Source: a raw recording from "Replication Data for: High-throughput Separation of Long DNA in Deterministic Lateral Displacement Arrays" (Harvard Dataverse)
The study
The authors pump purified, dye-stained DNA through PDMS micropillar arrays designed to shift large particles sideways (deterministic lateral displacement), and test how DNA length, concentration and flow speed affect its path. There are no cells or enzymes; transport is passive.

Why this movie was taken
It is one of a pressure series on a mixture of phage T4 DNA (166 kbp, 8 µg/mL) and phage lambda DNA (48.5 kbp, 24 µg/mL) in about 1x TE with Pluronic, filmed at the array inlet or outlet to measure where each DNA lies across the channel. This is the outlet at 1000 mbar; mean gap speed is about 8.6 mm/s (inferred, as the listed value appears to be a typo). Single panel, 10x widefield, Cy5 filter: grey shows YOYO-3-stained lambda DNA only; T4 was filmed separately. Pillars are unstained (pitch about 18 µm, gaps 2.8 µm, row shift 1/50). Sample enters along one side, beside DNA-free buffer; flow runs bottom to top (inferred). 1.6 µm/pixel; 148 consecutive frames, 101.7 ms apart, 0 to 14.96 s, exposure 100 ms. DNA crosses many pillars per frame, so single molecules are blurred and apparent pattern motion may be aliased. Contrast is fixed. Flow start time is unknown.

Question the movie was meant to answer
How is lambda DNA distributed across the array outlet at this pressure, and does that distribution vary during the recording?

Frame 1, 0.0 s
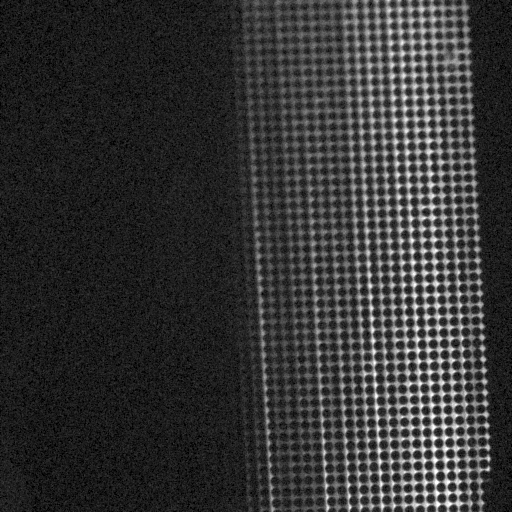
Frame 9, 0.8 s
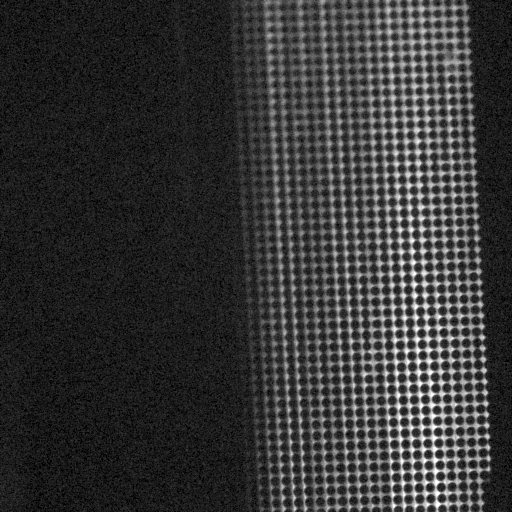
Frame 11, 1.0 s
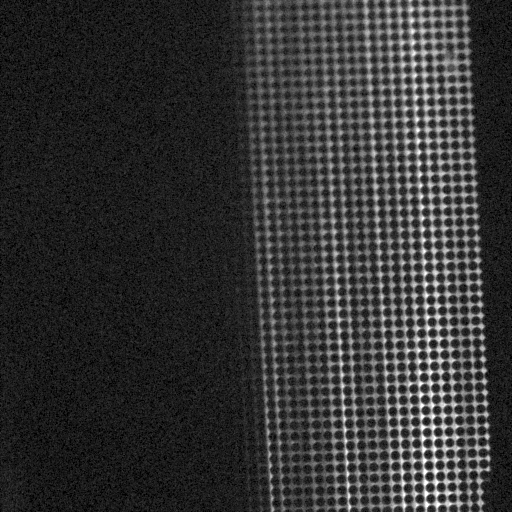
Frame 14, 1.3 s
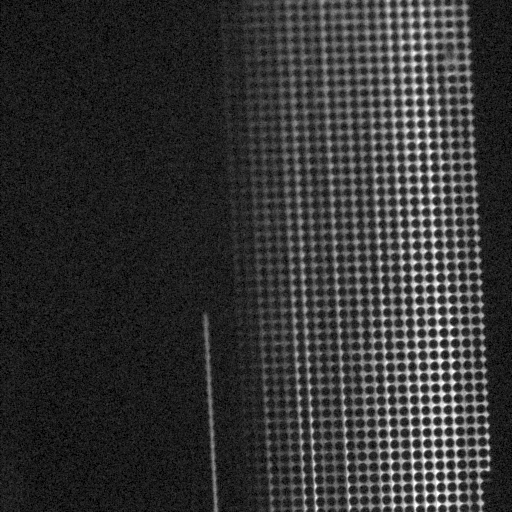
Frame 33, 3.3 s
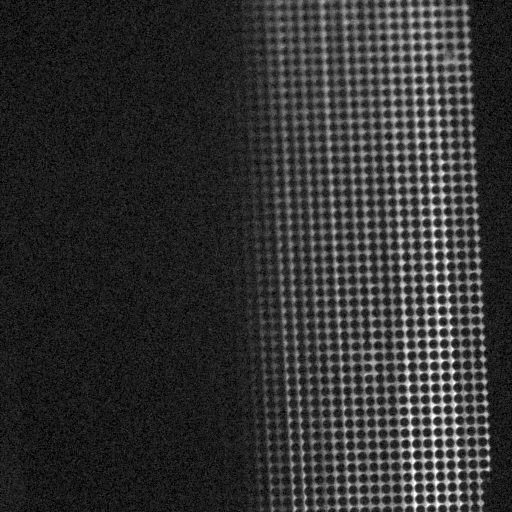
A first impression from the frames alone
Straight lanes suggest bumping, yet wall columns still carry DNA: two transport modes may coexist. Seen: lanes stay in one column through the roughly 45 visible rows, as bumped objects should. However, the outermost columns are only poorer in lambda, not empty, and the column that newly opens at the wall carries clear signal from its first rows in essentially all frames. Established: strict bumping leads DNA away from this wall, and a column opening there should fill mainly with material that crosses a column line. Inference: some lambda probably zigzags or leaks and resupplies the wall side while the DNA forming sharp lanes is bumped. The two modes could reflect different coil states, association with T4, or local concentration. The notes take lane straightness as evidence for bumping but do not reconcile it with the filled wall columns.

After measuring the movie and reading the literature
DNA keeps its lane except near wall
In two of three recordings of lambda DNA in a micropillar sorter, streaks far from the sample-side wall mostly stay in their lane over about 35 pillar rows, while about half of the traceable signal in the three lanes beside the wall comes from one lane further out.

Lane crossing beside the wall is seen in 2 of 3 lambda movies, and no dye or tracer control exists. The third, at 200 mbar, has wall columns too steady to test.

The array should push large objects along tilted columns away from the sample-side wall; small objects cross one column line per 50 rows. The first reader saw straight lanes yet filled wall columns and suspected two modes.

Both sightings hold. The column that opens at the wall jog reads 0.51 two rows later, against 0.52 in its neighbour and 0.75 at the peak, and is lit in 148/148 frames.

Lanes flicker, so I asked whether a downstream column repeats its own upstream flicker or its left neighbour's. In the 8 outer columns 3% of the traced signal crosses over 35 rows. In the 3 wall columns the share rises 0.10, 0.15, 0.30, 0.51 with distance; an ideal tracer reaches 0.71. Two of 3 wall columns exceed a shifted null, the third sits at its edge, and 1 of 8 outer columns exceeds it. Both movie halves, three lag windows, gamma-encoded values and synthetic controls agree. At 3000 mbar it is 0.47 against 0.08, with 3 of 3 wall columns above null. Columns 4-7 at 1000 mbar are not reliable.

Could the data handling make this? Frames are consecutive, not an excerpt. The 10x widefield view projects through depth, and 100 ms exposures average flow over the field, so molecules cannot be followed and the fraction is a statistical one. Smoothing is 0.5 px against an 11 px pitch. Symmetric blur does not create one-way transfer in the synthetic test. About half the wall variation is untraced (R2 0.37-0.54), so the fraction covers only the rest.

T4 at 200 mbar mostly stays, but its core crosses 0.17 [0.08,0.28], so a well-displaced DNA is not at zero. T4 at 100 mbar is undecided.

The cause is untested. A review I opened, PMC7770818, describes zigzag beside uncorrected sidewalls and displacement elsewhere. Fragments or free dye may be what crosses: the paper reports undisplaced 5 kbp DNA and short fragments in its sample. At 3000 mbar crossing reaches columns 4-13, 10 of 10 above null, which hints at a speed effect, from one movie per pressure. The filling of the new column from its neighbour is only weakly traced at 1000 mbar.

The paper's text gives averaged outlet profiles and partial displacement, without column-resolved crossing in the passages read; figures were unavailable. What is new is the DNA case and the per-column fraction. Two-colour imaging with dye and a simulation of the real wall would decide the cause.

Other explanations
1. Sidewall geometry alone (about 30%). For: strongest in columns 1-3; documented for uncorrected sidewalls. Against: at 3000 mbar crossing exceeds the null in 10 of 10 of columns 4-13, though a wall effect can reach several columns.
2. A separate zigzagging population (fragments, free dye) beside bumped lambda (about 35%, overlaps the best guess). For: the paper finds 5 kbp DNA undisplaced and shorter fragments in the original sample. Cannot be separated: one channel reports all YOYO-3.
3. Lambda switching mode by coil state, concentration or T4 association (about 20%). For: crossing spreads outward in the faster movie. Against: one movie per pressure, no molecule resolved, T4 not filmed at the same time.
4. Everything follows its column because flow is column-aligned (under 5%). Against: wall columns cross.
5. Misregistration, crosstalk or stuck signal (about 10%). Against at the wall: reverse term 0.06 [-0.13,0.24] and synthetic controls. For, elsewhere: negative reverse terms in columns 4-7 (all three lambda movies) and a nearly static wall signal at 200 mbar (CV 0.05).

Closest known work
Nearest opened: PMC7770818 (review). Without sidewall correction particles show an intermediate mode, zigzag next to the wall where side pillars are missing and displacement elsewhere. Same: mixed modes by position at a wall. Left as new: long DNA at mm/s, and a crossed fraction per column from natural fluctuations.
PMC11506467 (opened in part): uncorrected walls disturb streamlines and lower cell-sorting efficiency; correction helps. Cells, no column-resolved measurement.
PMC9611613 (source, opened): average displacement.
PMC10603618, PMC10893274 (not opened; abstracts): DNA waves in pillar arrays; possibly the origin of the fluctuations.
PMC5658425 (not opened; abstract): critical diameter in sieve-based devices.

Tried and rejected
Same-lag correlations under-read the slower wall columns, so a lag search and distributed lags were used. Brightness ratios cannot tell bumping from crossing.
Results against or outside the reading: 200 mbar wall columns unusable, and its columns 4-7 have reverse terms of -0.37 to -0.43; its columns 8-13 give an unphysical -0.13 (-0.27 with wide sampling). T4 200 mbar core crosses 0.17, so 'bumped' DNA is not at zero. T4 100 mbar single columns show positive reverse terms up to 1.03, unstable fits with slow flow. At 3000 mbar, outer columns cross 0.12 [0.08,0.18] at 18 rows with wide sampling but 0.08 at 35 rows, not the steady rise expected. 1 of 8 outer columns exceeds its null in both lambda movies. 1000 mbar wall R2 is only 0.37-0.54, so about half of the wall signal's variation is not traced at all. The new column's brightness over its neighbour at 200 mbar (1.48 falling to 0.97) is unexplained. No fifth movie was listed to open.

